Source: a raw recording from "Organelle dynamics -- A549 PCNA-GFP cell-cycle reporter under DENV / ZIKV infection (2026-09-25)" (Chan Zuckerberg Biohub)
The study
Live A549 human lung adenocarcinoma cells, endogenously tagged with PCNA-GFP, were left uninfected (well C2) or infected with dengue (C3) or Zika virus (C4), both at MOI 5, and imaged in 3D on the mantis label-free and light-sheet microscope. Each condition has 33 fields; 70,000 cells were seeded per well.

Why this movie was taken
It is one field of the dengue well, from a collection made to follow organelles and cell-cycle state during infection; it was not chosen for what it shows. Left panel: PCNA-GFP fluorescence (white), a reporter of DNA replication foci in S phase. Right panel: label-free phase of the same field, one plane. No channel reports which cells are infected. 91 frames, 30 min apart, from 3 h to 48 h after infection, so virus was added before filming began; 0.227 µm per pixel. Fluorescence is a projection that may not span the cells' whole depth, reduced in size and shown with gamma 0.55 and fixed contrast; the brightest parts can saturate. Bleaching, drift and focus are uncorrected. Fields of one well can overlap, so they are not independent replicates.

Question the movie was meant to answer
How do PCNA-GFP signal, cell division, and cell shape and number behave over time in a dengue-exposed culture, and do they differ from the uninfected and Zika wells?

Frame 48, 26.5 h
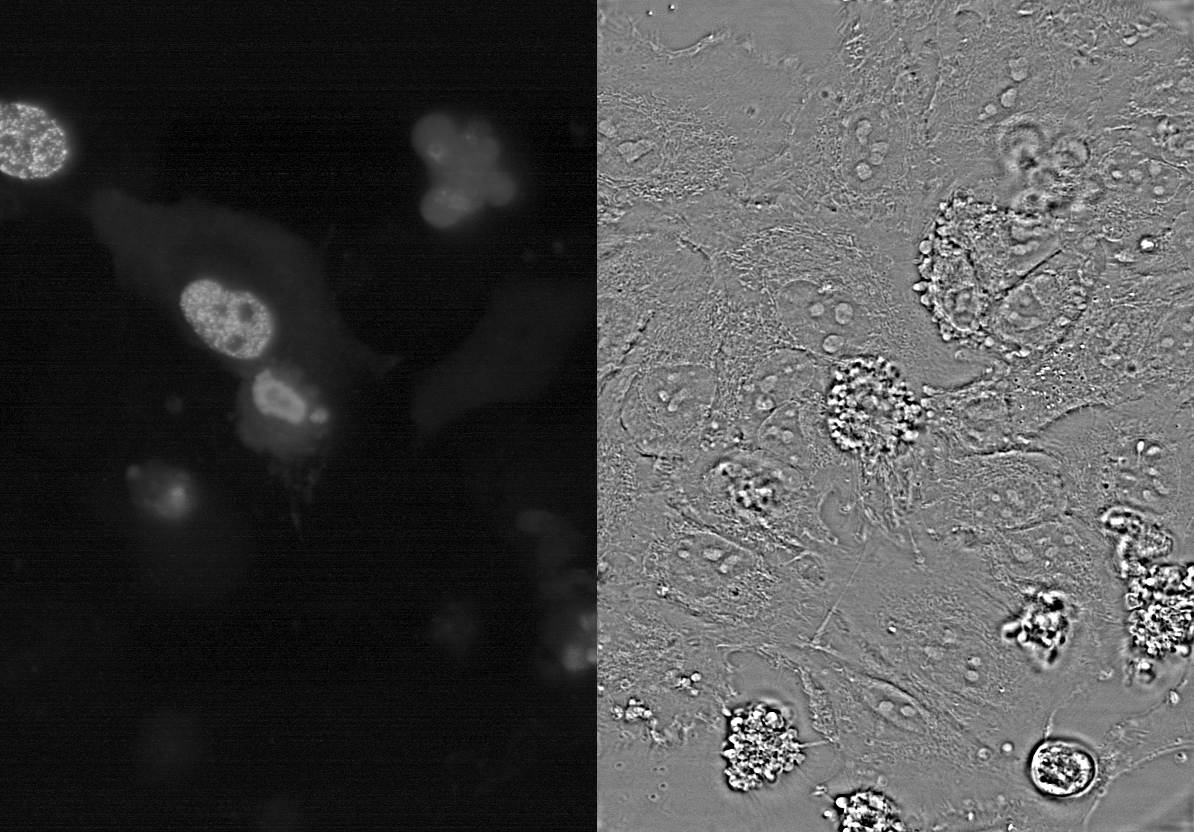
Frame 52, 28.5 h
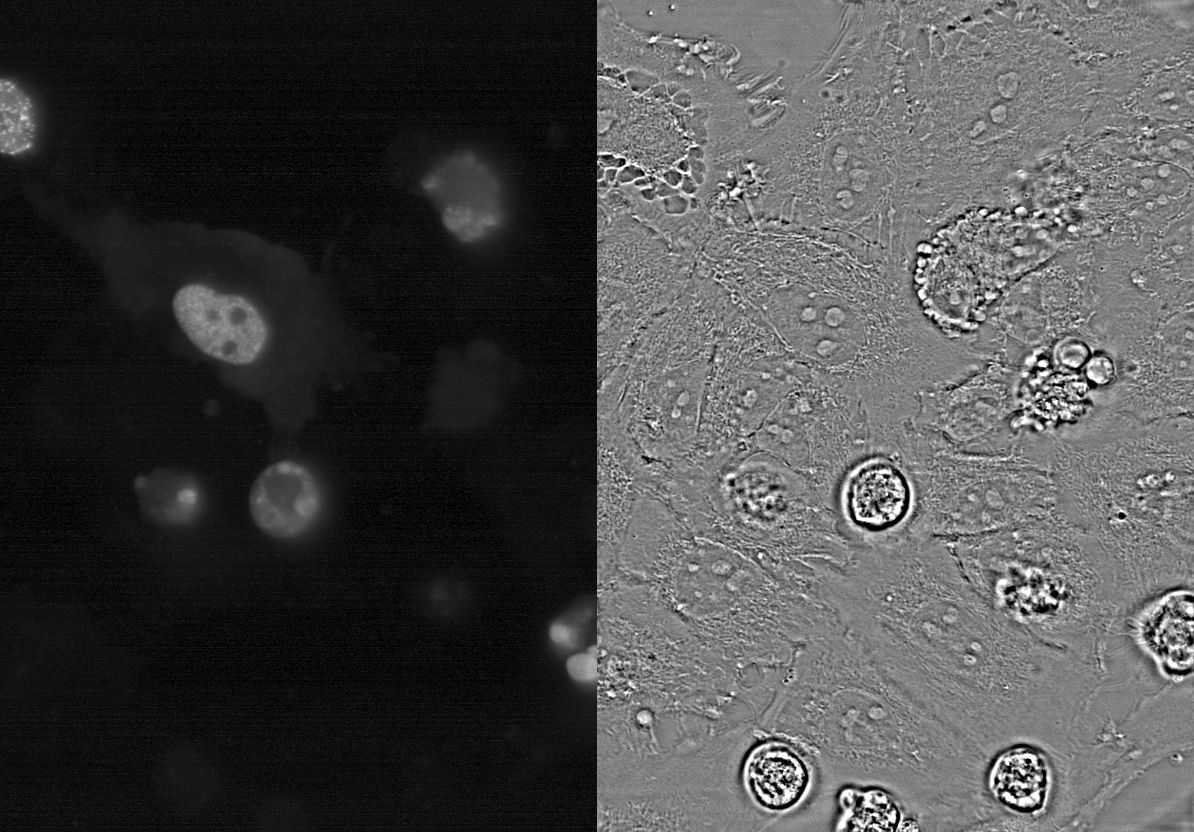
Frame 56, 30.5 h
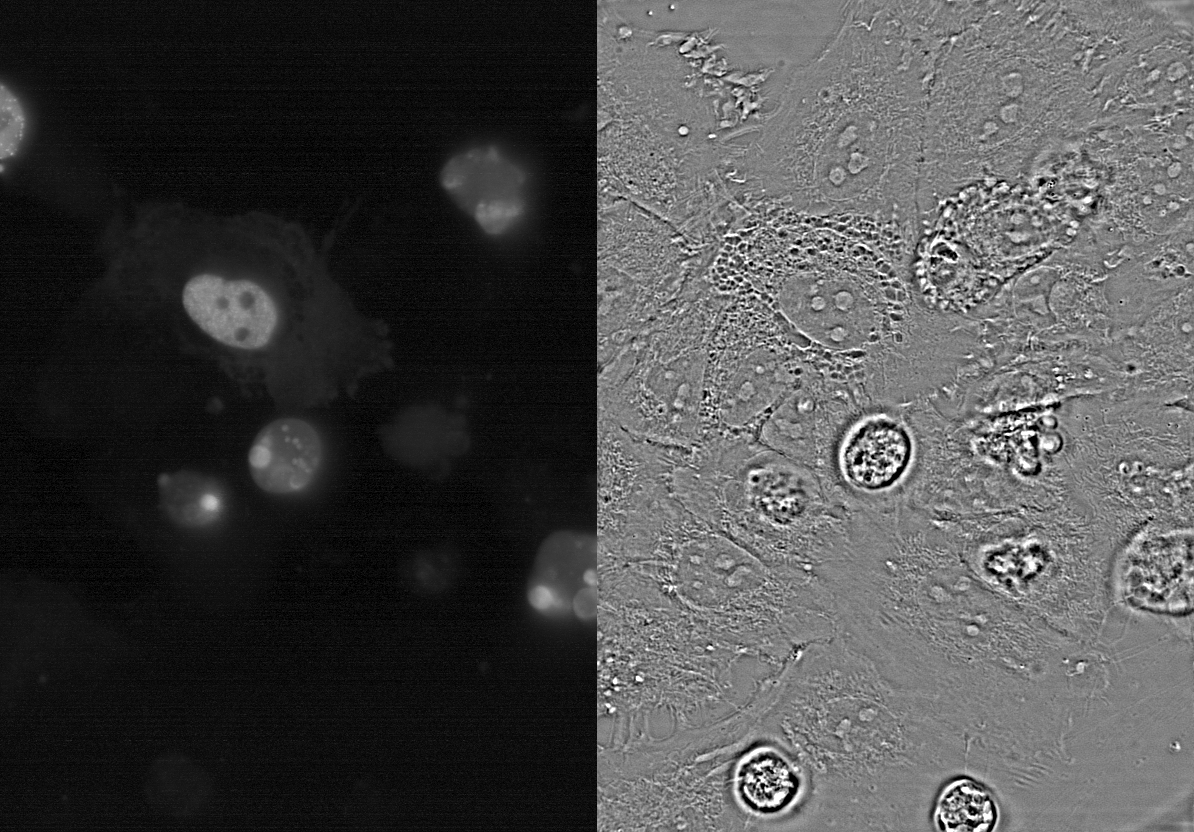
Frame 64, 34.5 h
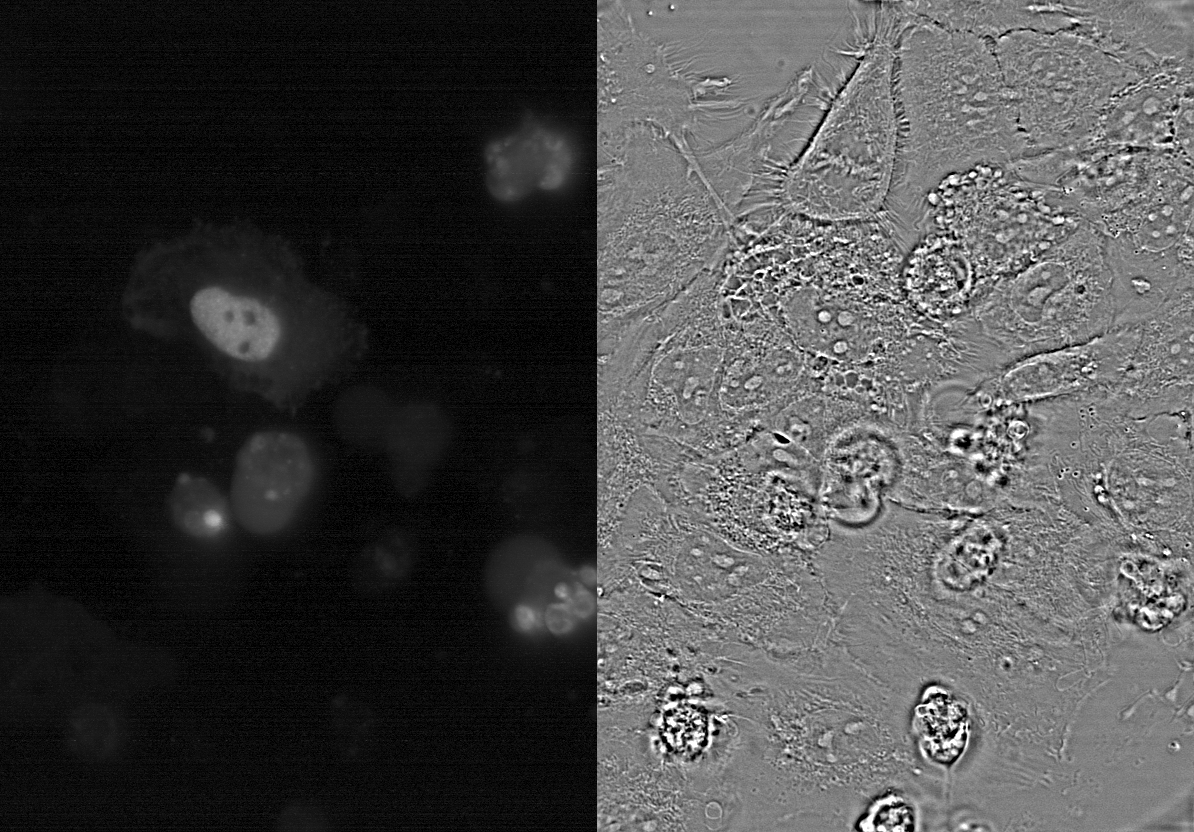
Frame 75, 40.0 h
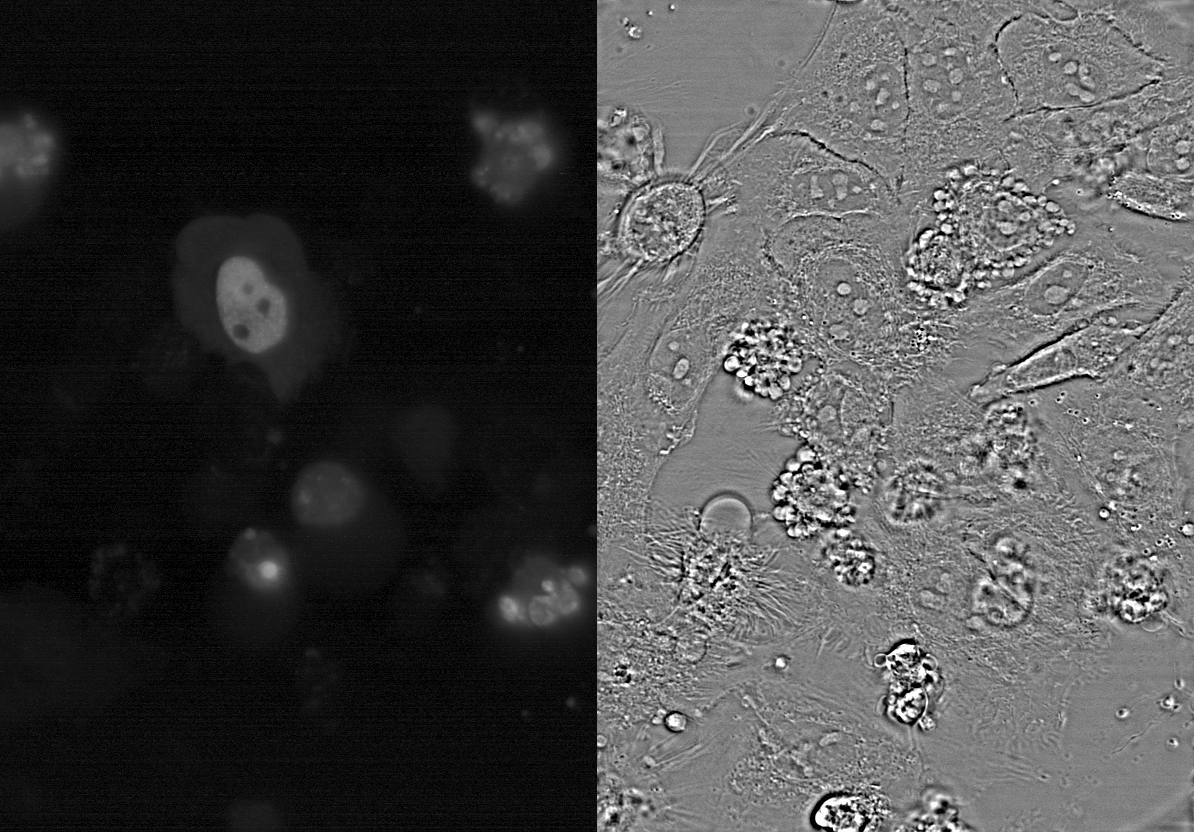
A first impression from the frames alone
Long-lasting cytoplasmic vacuolation that fully clears in a living cell of a dengue-exposed culture. Seen: clear compartments appear at 29.0 h, ring much of the nucleus by 30.5 h, enlarge into an arch, and are gone by 40.0 h. Cytoplasmic PCNA shows matching holes. The cell stays flat with an intact nucleus, then respreads and lives about 6 h more. Known: flaviviruses remodel ER, and Zika can cause ER-derived vacuoles that usually precede death. Inference: this may be a resolving ER or endosomal stress episode rather than a step straight into paraptosis-like death. The reversal is the unusual part.

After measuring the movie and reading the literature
Some dengue-exposed cells foam up, then clear
In wells exposed to dengue virus, 3 of 5 lung cancer cells followed by eye filled with clear bubbles about a day after exposure and then lost them within about 3 to 11 hours while still flat, and the two of these whose end could be followed collapsed roughly 6 and 9 hours later.

What could not be tested comes first. There is no marker for ER, endosomes, infection or death, no 3D stack, and one well per condition. What follows is a description of cells, with cause and mechanism inferred.

The foam is real. In the upper daughter, fine perinuclear cytoplasm turns into packed clear compartments at 29.0-30.5 h, peaks near 33 h and is gone by eye at about 40 h. Compartment area rises from at most 421 px to 2618 px and falls to 275-681 px, so the end level overlaps but does not cleanly match the start. Cytosolic PCNA is lower inside the compartments than under shifted masks in 11 of 11 frames from 30.0 to 35.0 h. The test is weak before and after that, and one frame goes the other way. Internal compartments are thus shown at the peak; their clearing rests on phase, in one plane. The cell did not respread: it shrank to about two-thirds of its area, then collapsed at 46.0-46.5 h.

Of five dengue-exposed cells or pairs that I followed, three cleared by eye: this cell, its left neighbour in about 3 h, and one in a second field in about 3.5 h. One pair cleared partly and revacuolated, and one cell collapsed without clearing. Two of the three that cleared had a known end, and both collapsed, about 6 and 9-10 h later. Other vacuolated cells were not followed. In the Zika field the form is different, broad clefts; two of three followed cells lost them, and their later death is inferred from place. Two uninfected fields showed persistent round droplets and no honeycomb in 24 and 22 sampled frames.

I favour swelling of ER or nuclear envelope, because compartments arise across a perinuclear network and touch the nuclear rim. Swollen endosomes or macropinosomes remain a serious rival. Exposure to virus is associated with it here, but a well effect or a response to dying neighbours is open. Clearing should not be called recovery, and two deaths in wells where death is common do not show that the episode leads to death.

The nearest paper that I opened, PMC6971992, reports ER-derived vacuoles before paraptosis-like death in Zika. PMC11581322 reports transient endosomal vacuoles with BK polyomavirus. What is left as new is clearing before collapse in dengue-exposed A549, in a small count. The primary Zika time-lapse paper could not be opened and may already show it. The next test is the 3D stack and all 99 fields, then live ER and endosome markers with a dengue reporter.

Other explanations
1. Macropinosome or endolysosomal swelling: about 30-35%. For: clear and reversible; A549 drug-induced methuosis is reported (PMC9267113, abstract only). Against: onset throughout a perinuclear network, contact with the nuclear rim. Untested without markers.
2. Lipid droplets: about 3% for these cells. Uninfected droplets are round, separate, very dark and persistent.
3. Surface folds, overlying neighbour, focus: about 3% for appearance (matched PCNA holes). For disappearance, movement out of the phase plane is about 10% in A and more in cells with no PCNA check.
4. Culture, density, light or well effect, not virus: about 20%. No honeycomb in two uninfected fields, but n is one well, and they were sampled, not scanned.
5. Response to dying neighbours, not own infection: about 15%. Dying cells precede onset in the main field; infection is unreported.
6. Clearing as recovery: not supported. 2 of 2 dengue cells that cleared and had a followed end collapsed hours later; but this small count does not show that vacuolation causes the death.
Rivals 1, 4 and 5 overlap with each other and with the main explanation (they concern origin, cause and trigger separately).

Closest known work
Nearest opened: PMC6971992, a review saying that time-lapse and EM showed ER-derived vacuoles in Zika-infected cells that eventually resulted in paraptosis-like death. Same: flavivirus, vacuoles, later death. Left as new: in dengue-exposed A549, vacuoles cleared by eye in 3 of 5 followed units before collapse in the 2 with known end.
PMC5470047 (Monel 2017, the primary Zika paper): not in the open collection, not read; may show clearing.
PMC7508361 (opened by word search): Zika-infected human myoblasts, vacuolization and ER changes by EM at 48 h; fixed endpoint, no clearing in passages read.
PMC11581322 (opened by word search): BK polyomavirus, transient vacuolization from overloaded endo-/lysosomes, in a fraction of renal cells. Same: reversible. Differs: early entry event, endosomal, no gross cytopathic effect when cleared.
PMC9640912 (opened by word search): live ER reporter in dengue; no match for vacuole, dilation, collapse or transient; main text not read.
PMC8121593 (abstract only): dengue vacuolizes monocytic phagocytes. PMC9267113 (abstract only): drug-induced methuosis in A549. PMC11496782 (opened by word search): general passages only.

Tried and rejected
First tracking failed on a wrong seed, repeated. Whole-image phase contrast rises in every movie, uninfected included, so cannot score vacuoles. No whole-field automatic count was made: droplets and dead cells would trigger it, so other fields were scored by eye. Dropped: 'respreads' (area falls), 'rather than a step into death' (both followed ends were collapse), the 2 h clearing time for cell B (remnants at 29.5 h make it 2.5-3.5 h), and any PCNA-hole claim outside frames 55-65. The S-phase link is n=1.
Could processing produce it? Phase is one plane, so a vacuole leaving that plane would look cleared; PCNA is a projection that may miss depth, with gamma and size reduction that alter contrast. In cell A phase and PCNA holes appear together, which argues against a display artefact; after frame 65 the PCNA test is too weak to confirm the clearing independently. Other cells were judged on phase alone. Sampling every 30 min blurs onset and end; excerpted frames in the uninfected movies leave gaps up to about 2 h in the 26-35 h window, longer earlier.

